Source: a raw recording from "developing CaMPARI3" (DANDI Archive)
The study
CaMPARI is a fluorescent calcium sensor that violet light converts permanently from green to red while calcium is high. Its fluorescence also dims reversibly on binding calcium, the opposite sign to GCaMP. The authors expressed CaMPARI1 and candidate variants in mice with viral vectors and compared them by two-photon imaging of living visual cortex.

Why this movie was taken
It is one of many recordings made to compare variants. Living mouse phpV9-4 expresses CaMPARI1 variant 9 from a systemically injected PHP.N-capsid virus. Visual cortex, 140 µm deep by the recording's name, 950 nm excitation, during visual stimulation (type and timing not stored). Left: fluorescence, darker when calcium rises. Right: same area, dimming below each pixel's 85th percentile in this clip, in noise units (1 black, 24 white). Excerpt of 59.6 s, 150 frames 0.4 s apart, each averaging 12 raw frames, smoothed in time and space. Small crop; place and time were chosen using the authors' traces to include their clearest local dip, so not random. Motion and bleaching uncorrected; faint flickering mottle is noise; tissue movement, bleaching, stray light or vessel shadows can also show. Scale not recorded.

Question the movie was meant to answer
Does the fluorescence of this variant change during visual stimulation, and if so where, when and for how long?

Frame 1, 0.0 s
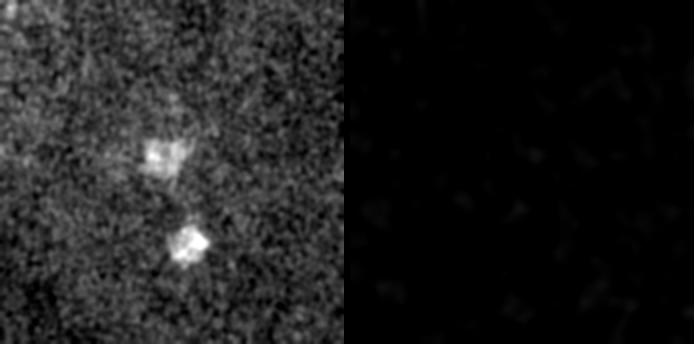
Two cell bodies in the upper visual cortex are at or near their brightest, which for this sensor means calcium close to its resting level in this clip. The map of dimming is almost empty over both somata. At about 140 µm these are probably layer 2/3 neurons, although neither promoter nor cell type is given. The upper soma has a darker centre, possibly nucleus, and short extensions that look like the bases of dendrites. The lower one is compact and brighter, which could reflect more sensor, lower calcium or better focus. Few cells stand out above the surrounding neuropil, as expected if the systemic virus gave most cells little sensor.

In a neuron, synaptic drive from a visual stimulus triggers spikes, voltage-gated channels let calcium in, and pumps and exchangers then clear it over hundreds of milliseconds to seconds. In CaMPARI, calcium-loaded calmodulin grips its partner peptide and distorts the attached fluorescent protein, so an active cell should darken and then recover. Unlike violet-driven conversion, that dimming is reversible.

The test is whether either soma darkens on its own, and for how long. Dimming shared with neighbouring tissue would instead suggest movement or bleaching. One frame cannot establish absolute calcium.

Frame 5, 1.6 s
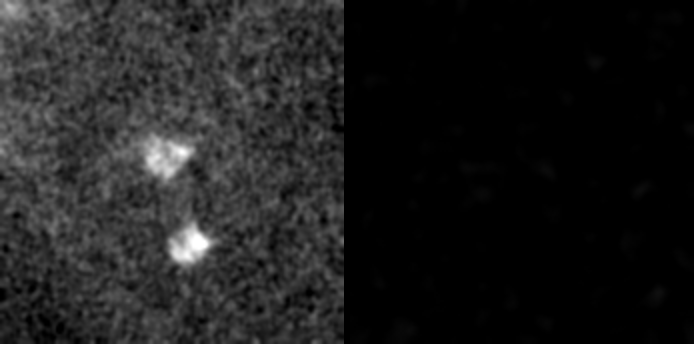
Neither neuron shows a calcium rise over these 1.6 s. CaMPARI stays bright in both somata and the dimming map over them remains essentially empty, so any spiking here was too sparse to darken this variant detectably. Silence cannot be claimed, because a few action potentials could be lost in the noise, and the stimulus timing is unknown.

Only outline changes. The upper soma comes to look like a triangle with a clearer rim around a dimmer centre, compatible with sensor in the cytoplasm around a nucleus, and its faint upper extensions fade, leaving the tapering corner as the likeliest dendrite base. The total signal of each soma hardly changes, so falling calcium, which would brighten this sensor, is not the cause. The opening frame is grainier than those that follow, so the sharpening is probably noise averaging out rather than the cells or the tissue moving.

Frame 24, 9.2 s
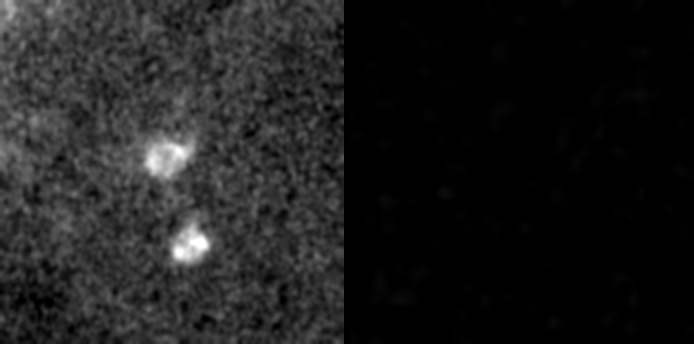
Both neurons still sit at their calcium baseline. Over these 7.6 s neither soma darkens for any sustained time, the map of dimming over them stays essentially empty, and the neuropil shows no shared dimming. Extrusion and buffering are probably holding resting calcium low, with any spikes too few to load enough CaMPARI to see. In other recordings, mouse layer 2/3 neurons fire sparsely and often prefer particular stimuli, so a stimulus could be on without driving these two cells; its timing is unknown. The nearly steady brightness also argues against rapid bleaching, though not against a slow loss, making this a usable baseline for a later dip.

The upper soma still looks like a rim around a dimmer centre, compatible with a sensor-poor nucleus. However, its corner and rim, and the lower soma's bright patches, vary from moment to moment while the somata hold their positions, so these variations are probably noise rather than changes in the cells.

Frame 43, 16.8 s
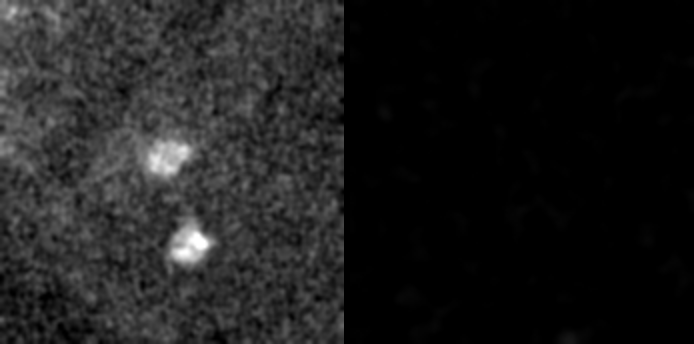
Both neurons remain at their calcium baseline, now for almost 17 s. Neither soma darkens and stays dark in this interval, and the dimming map over them shows only faint mottle. Any calcium entering through sparse spikes is probably buffered and pumped out before enough CaMPARI binds it to dim the cell visibly. Either no effective stimulus has come yet or these cells do not prefer it; without stimulus timing the two cannot be separated.

The lower soma's brightest patch stays on the same side throughout, so that part of its pattern is probably a real unevenness in sensor or cytoplasm around organelles, rather than the flicker I suggested earlier. The upper soma's bright corner is weaker at the end, but it has fluctuated before and the map shows no matching signal, so it is not evidence of local calcium entry. A faint streak in the neuropil beside that soma appears only at the end and could be a passing process or noise.

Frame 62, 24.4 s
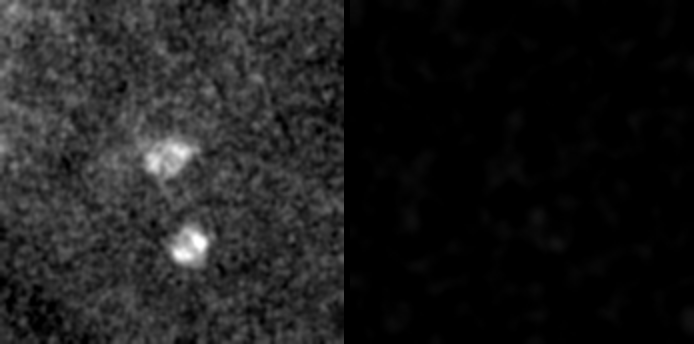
Both neurons stay at their calcium baseline, now for more than 24 s. CaMPARI in each soma remains about as bright as before, so calcium entry has not outpaced buffering and extrusion enough to darken either cell visibly. At the end the map of dimming has a few faint patches on and near the somata, but similar ones lie in the neuropil, and a spot at the lower soma's edge at 22.0 s did not persist. None is yet a calcium response.

The upper soma's tapering corner is bright again, which supports a real cytoplasmic extension, probably a dendrite base, rather than local calcium entry when it looked weak. The lower soma alternates between a pointed and a rounder outline within about a second, too fast and reversible for remodelling and more likely tissue jitter or noise. The faint streak beside the upper soma did not persist, so it was probably noise or a process briefly in focus.

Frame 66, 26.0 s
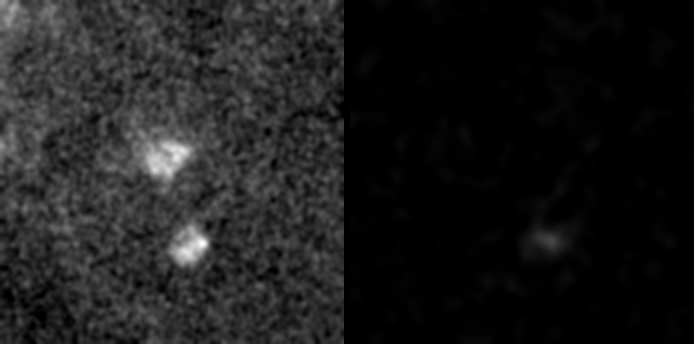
The lower neuron is probably beginning a calcium rise, the first sustained one in this clip. CaMPARI there darkens step by step: the map of dimming brightens first at one edge of the soma from 24.8 s, then widens over much of the cell by 26.0 s, when about a quarter of the soma's brightness above the neuropil is gone. The upper neuron shows no matching signal and keeps its position, which argues against bleaching, tissue movement or a general focus change. A burst of spikes would open voltage-gated channels faster than pumps can clear the calcium, and the sensor's own binding would slow the visible onset.

The dimming averages about 7 noise units over the soma, well above the neuropil. The half facing the upper neuron has lost about 30% and the far half about 15%, so its start is uneven even as a fraction of the sensor present. Faint dimming also runs from that side into the neuropil, possibly a dendrite sharing the rise.

The faint patches at the lower soma at 24.4 s, which I discounted, were probably the start of this.

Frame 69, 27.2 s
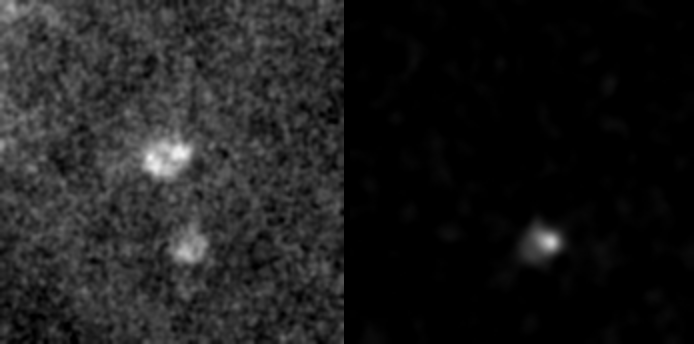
The lower neuron is now in a clear calcium rise, which is still growing at 27.2 s. Its CaMPARI darkens at each step, and the soma has lost about half of its brightness above the neuropil, while the map of dimming climbs from faint to near white at its peak. A climb lasting over 2 s since 24.8 s suggests continued spiking, with calcium entering faster than it is extruded, although slow sensor binding and the smoothing in time could also stretch it.

Dimming covers the soma but peaks where its brightest patch lay; more sensor there gives a larger drop, so that peak need not mean local calcium entry. The half facing the upper neuron is different: it has lost about 60% of its own brightness and the far half about 40%, which sensor amount alone does not explain. Calcium probably rises slightly earlier on that side, perhaps because a dendrite joins there, or the far half holds more of a slower nucleus. The upper neuron stays bright and does not shift, which argues against bleaching, shared shadow or movement.

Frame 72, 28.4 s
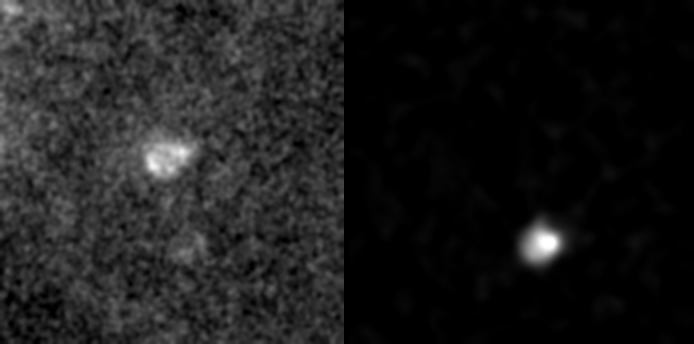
The lower neuron's calcium is still climbing, now about 3.6 s after the first signs, and much of its CaMPARI is probably calcium-bound. The soma darkens at every step until only about a fifth of its brightness above the neuropil remains, while the map of dimming fills the whole cell body and reaches its white limit on one side, so any further rise there would be hidden on the map. The side away from the upper neuron, which lagged by most of a second at the half-way point, has nearly caught up, which fits one rise spreading through the whole cell rather than a lasting local one. Repeated spiking probably keeps calcium entry ahead of the pumps, though slow unbinding could also let dimming accumulate.

The upper neuron stays bright and in place as its neighbour fades. This selective response could reflect visual tuning or spontaneous firing. The map also bulges on the side facing the upper neuron, possibly the base of a dendrite; the very faint line beyond it barely exceeds the mottle.

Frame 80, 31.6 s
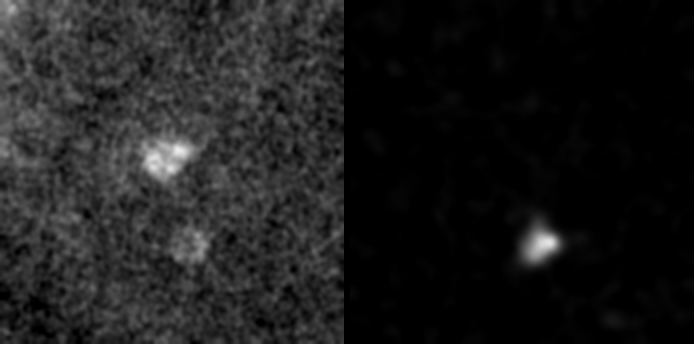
The lower neuron has passed its calcium peak and is starting to recover. Its CaMPARI is dimmest at about 28.8 to 29.6 s, when the soma nearly merges with the neuropil. It then brightens slowly, and more clearly by 31.2 s, as the map of dimming falls below its white limit. Spiking has probably slowed or stopped, so pumps and exchangers now outpace entry and calcium leaves the sensor. Only about a fifth of the lost fluorescence is back after about 2 s, far slower than the main fall, which could reflect slow unbinding, buffered calcium or some remaining spikes.

Fluorescence returning in the same place shows that at least this part of the loss was reversible, which bleaching could not produce, and the upper neuron stays bright throughout. The soma reappears as a faint ring, possibly cytoplasmic sensor around a nucleus. Dimming lingers most where the brightest patch was, probably because more sensor lies there. The short stub that projects from the soma toward the upper neuron, brighter than neuropil before the event, has also dimmed, so it is probably the base of one of this cell's dendrites sharing the calcium rise; nothing farther along it is clear of the mottle.

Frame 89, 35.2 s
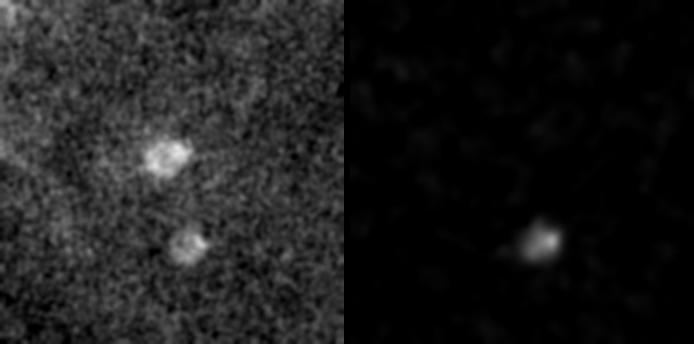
The lower neuron is gradually clearing its calcium load, but is less than half recovered about 6 s after its deepest dimming. CaMPARI in the soma brightens from a faint remnant to a distinct cell body at about half its starting brightness above the neuropil, while the map of dimming falls from near white to mid-grey, with a brief pause near 32 to 33 s but no second climb beyond noise. Spiking has therefore probably stopped or become too sparse to offset extrusion. The slow tail may partly belong to the sensor: purified CaMPARI1 releases calcium at about 0.29 per second, a half-time near 2.4 s, more slowly than CaMPARI2 [PMC6202339], though this variant's rate is not given. Residual calcium could produce the same tail.

The brightest patch returns on its original side, where absolute dimming also remains strongest, which supports uneven sensor rather than a separate local calcium signal. The ring I described at 31.6 s gives way to this patchy pattern, so it is weak evidence for a nucleus in this cell. The upper neuron stays bright, showing a clearer rim and dim centre for a time, with no comparable dimming.

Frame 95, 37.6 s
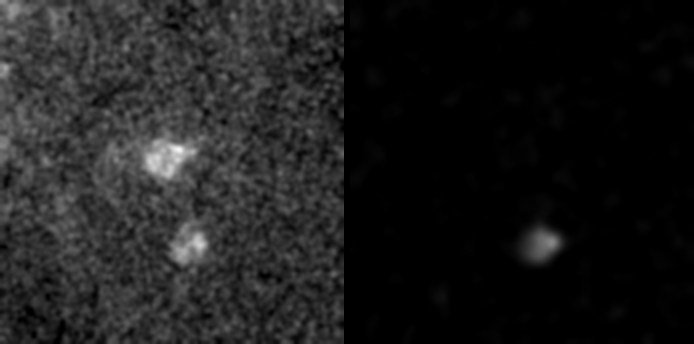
The lower neuron is still unloading calcium, but only slowly. About 8 s after its deepest dimming, CaMPARI in the soma is only slightly brighter than at 35.2 s, just under half of the lost fluorescence is back, and the map of dimming eases just a little, staying mid-grey over the whole cell body without a second climb. Recovery that slows as it proceeds would fit pumps and exchangers working on a shrinking calcium excess, or slow unbinding from the sensor, and sparse spiking could also hold calcium slightly raised. A change this small over 2 s is near the noise, so it cannot separate the three.

Absolute dimming stays strongest on the bright-patch side, but both sides of the soma have regained about the same fraction of their own brightness, consistent with one cell-wide recovery.

The upper neuron stays bright, and its tapering corner returns without matching dimming. The faint, roughly soma-sized patch beside it looks clearer after about 36 s, but the tissue there was slightly brighter than ordinary neuropil from the start of the clip and other neuropil brightens at the same time. It is possibly a weakly expressing or out-of-focus cell, not one that has just appeared.

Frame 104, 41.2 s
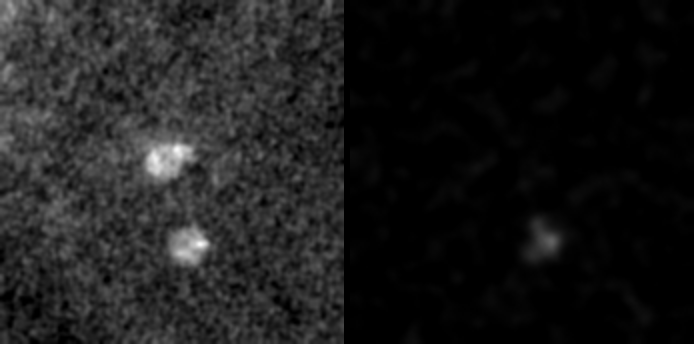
The lower neuron has shed roughly two-thirds of its calcium-driven dimming, but is not yet at baseline about 12 s after the deepest point. CaMPARI in the soma keeps brightening to about 70% of its starting level above the neuropil, with its brightest patch strong again on the original side, while the map of dimming falls from mid-grey without a second climb; the map's display makes the remaining third look fainter than it is. With little or no new spiking, extrusion is probably removing the excess, and slow release from the sensor could lengthen this tail. The whole recovery so far fits one slow decay with a time constant near 10 s, against a rise of about 4 s. That is about three times slower than purified CaMPARI1 releases calcium [PMC6202339], so unless this variant holds calcium longer, lingering calcium or sparse spikes probably contribute.

The remaining dimming breaks into uneven lobes, strongest on the bright-patch side. Each side has regained a similar fraction of its own brightness, so the lobes more likely reflect uneven sensor and noise than local calcium.

The upper neuron stays bright with no matching dimming.

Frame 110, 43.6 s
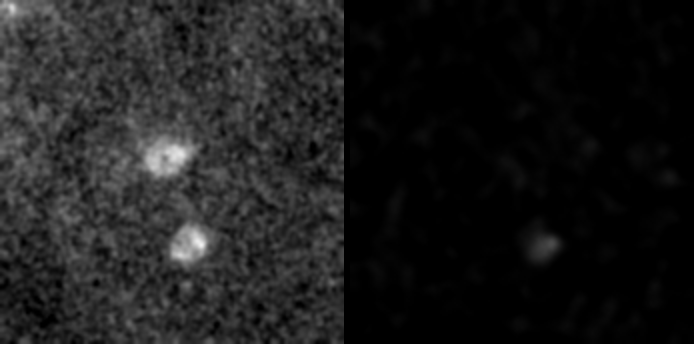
The lower neuron keeps recovering slowly, with roughly 30% of its calcium response still present about 14 s after its deepest dimming. Its CaMPARI is bright across most of the soma again, at nearly three-quarters of its starting level above the neuropil, and the map of dimming hovers at a weak level, ending only slightly lower than at 41.2 s. With no second climb, renewed strong spiking is unlikely. The last calcium may be leaving slowly, or the sensor may be releasing it slowly. Slow bleaching or drift can account for only part of this residue, because the upper soma has lost only about 6% over the same time.

The separate lobes merge within about a second into one patch on the originally brightest side, which supports noise and uneven sensor over local calcium signals.

The upper neuron shows no comparable dimming. Its dim centre, possibly the nucleus, becomes clearer, but its contrast has come and gone throughout, as has the bright spot at the far edge of the tissue. Neither soma shifts, so these changes are more likely noise or brief jitter than a lasting change of focus.

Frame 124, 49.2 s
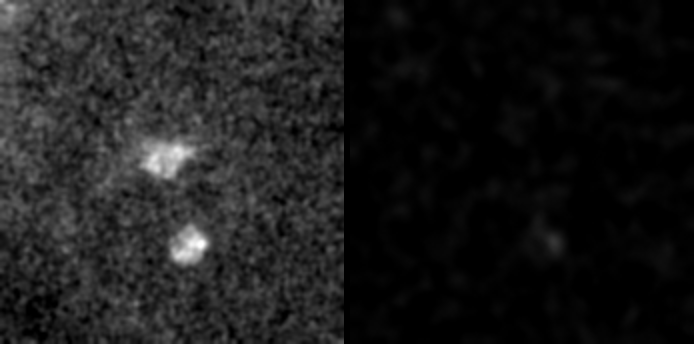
The lower neuron has recovered more than four-fifths of its lost fluorescence about 20 s after its deepest dimming, and is approaching its calcium baseline. CaMPARI in the soma reaches about 85% of its starting level above the neuropil, with its brightest patch on the original side, while the map of dimming sinks from weak to fainter still, remaining above the mottle at the soma. The small rise at 48.4 s is gone by 49.2 s, so it is not evidence of new spiking. Most of the calcium has probably been pumped out, with the sensor perhaps releasing the last of it slowly. The further brightening shows that much of the residue at 43.6 s was reversible. What is left is harder to read, because the neuropil has also dimmed by a few per cent since the start and the upper soma's loss is similar in kind, so slow bleaching or drift probably contributes.

The upper neuron again shows no response of its own. Its dim centre fills in and it becomes a triangle with a tapering corner, resembling its early outline. Noise or slight jitter explains this better than remodelling within seconds.

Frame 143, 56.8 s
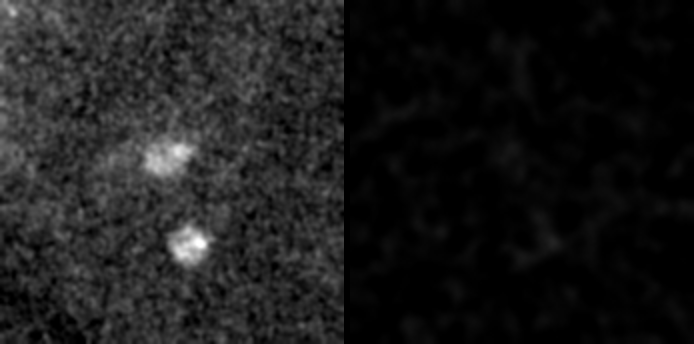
The lower neuron's recovery has levelled off about 27 s after its deepest dimming, probably at or near its calcium baseline. Its CaMPARI stays bright, with the strongest patch on the original side, at about 85% of its starting level above the neuropil. The weak dimming there lingers to about 54.4 s, then breaks up into fainter patches by 56.8 s. Extrusion has probably caught up with any remaining calcium entry. The shortfall need not be calcium: the upper soma has also slipped, by roughly 7%, and the map of dimming has crept up across the neuropil, which fits slow bleaching or drift through the whole tissue. A small part peculiar to the lower cell may still be slow calcium or sensor release.

The upper neuron shows no distinct response, only this slight slow loss, and its shifting rim and corner are no larger than earlier flicker.

Within this clip so far, one of two cells responded once: a rise of about 4 s, then a recovery with a time constant of about 10 s, about two-thirds done within 12 s. That selectivity fits spiking in one neuron, but without stimulus timing it could be visually driven or spontaneous.

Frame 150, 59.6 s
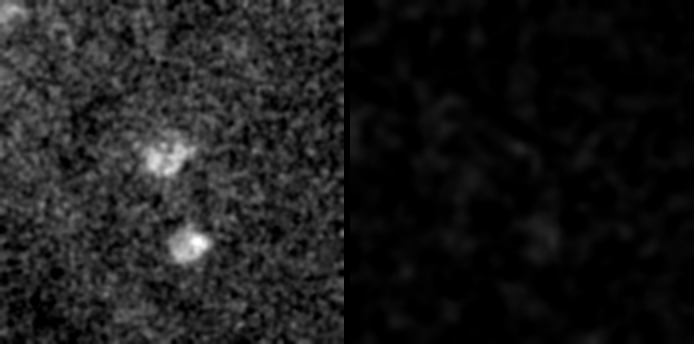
Both neurons end the clip near their calcium baseline, and neither fires strongly enough to darken CaMPARI again. The lower soma stays bright, with its strongest patch on the original side, at about 86% of its starting level above the neuropil, and the upper soma at about 91%. Faint dimming on the lower soma weakens at 58.4 s and is stronger at 59.2 to 59.6 s, but it covers both cells and the neuropil at similar small levels, so it is not a new calcium rise. Slow bleaching or drift through the tissue probably accounts for most of what is missing, so the exact end of the recovery cannot be fixed.

The upper neuron's dim centre seems to reappear at the end, but the final frame is noisier than the rest, so this says nothing reliable about its nucleus or calcium.

This variant therefore reported one largely reversible response in one of two cells, starting near 24.8 s, deepest around 29 s and about two-thirds recovered by 41 s. Its isolation fits a burst of spikes, but one event without stimulus timing cannot show that vision drove it.

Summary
In a neuron, spikes open voltage-gated channels and calcium enters, then buffers, pumps and exchangers bring it back down. CaMPARI dims while calcium is bound, so an active soma darkens and then recovers. Two cell bodies, probably layer 2/3 neurons, held nearly steady brightness from 0 to about 24 s, with no sustained dimming. From about 24.8 s the lower one darkened step by step, and at 28.8 to 29.6 s it had lost about 84% of its brightness above the neuropil, probably because repeated spiking brought calcium in faster than it was cleared. It then recovered with a time constant of about 10 s: about a fifth of the loss was back by 31.6 s and two-thirds by 41.2 s. It levelled off in the fifties at about 86% of its starting brightness. The upper neuron showed no response, but slipped slowly to about 91% while the neuropil also dimmed slightly, so slow bleaching or drift probably explains most of the lower cell's final shortfall. Recovery in place shows that most of the event was not bleaching, and the bright, stationary neighbour argues against shared movement or shadow.

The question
The movie answers this partly. Fluorescence of this variant does change: one of two visible somata dims strongly and largely reversibly, across the whole cell body and probably the base of one dendrite. Onset is near 24.8 s, the deepest dimming is around 29 s, and half the loss is regained by about 38 to 39 s. Compare 24.4 s (baseline), 28.4 and 31.6 s (strong dimming), 41.2 s (about a third remaining) and 59.6 s (near baseline). The neuropil shows no clear response, only a slow decline of about 3% in raw signal. Whether vision caused the event cannot be decided, because stimulus timing is missing and it happened once. The clip was also chosen for its clearest dip, so it says nothing about how often cells respond.

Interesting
1. The lower neuron darkens over about 4 s but recovers with a time constant of about 10 s. Purified CaMPARI1 releases calcium at about 0.29 per second, a time constant near 3.4 s [PMC6202339], so either this variant holds calcium longer, or lingering calcium or sparse spiking adds to the tail. A cell in another recording of this variant from the same mouse also recovers with a time constant of about 10 s, which hints at the sensor but does not prove it. I am confident of the asymmetry, not its cause. Measuring unbinding in purified protein, and recording spikes electrically during imaging, would separate them.

2. The neighbouring neuron stays bright throughout. Nearby cells in mouse visual cortex are diverse in tuning, with only weak clustering [PMC4974656], so a stimulus could drive one and not the other; spontaneous firing or a weaker sensor response are alternatives. In published CaMPARI1 recordings from this area, gratings shown for 4 s dimmed some neurons [PMC9871923], and the fall here lasts about 4 s, but this movie's protocol is not stored. In the other recording from the same mouse, a fall of similar length starts within about 1 to 2 s of the same point after recording began, which would suggest a shared stimulus if both ran the same sequence. One coincidence is weak evidence. Repeated stimuli of known timing, with blank trials, would test it.

3. The dimming is larger where CaMPARI is brightest, but as a fraction of the sensor present the bright and dim sides finish alike, so uneven sensor explains most of that pattern. During the fall, though, the half of the soma facing the upper neuron, where a process leaves the cell, runs ahead and reaches half its loss about 0.8 s before the far half; the difference is gone in recovery. Earlier calcium near a dendrite, or a slower nucleus in the far half, could cause it. I am fairly confident of the lead, with low confidence in its cause. Faster imaging with a nuclear marker would test it.

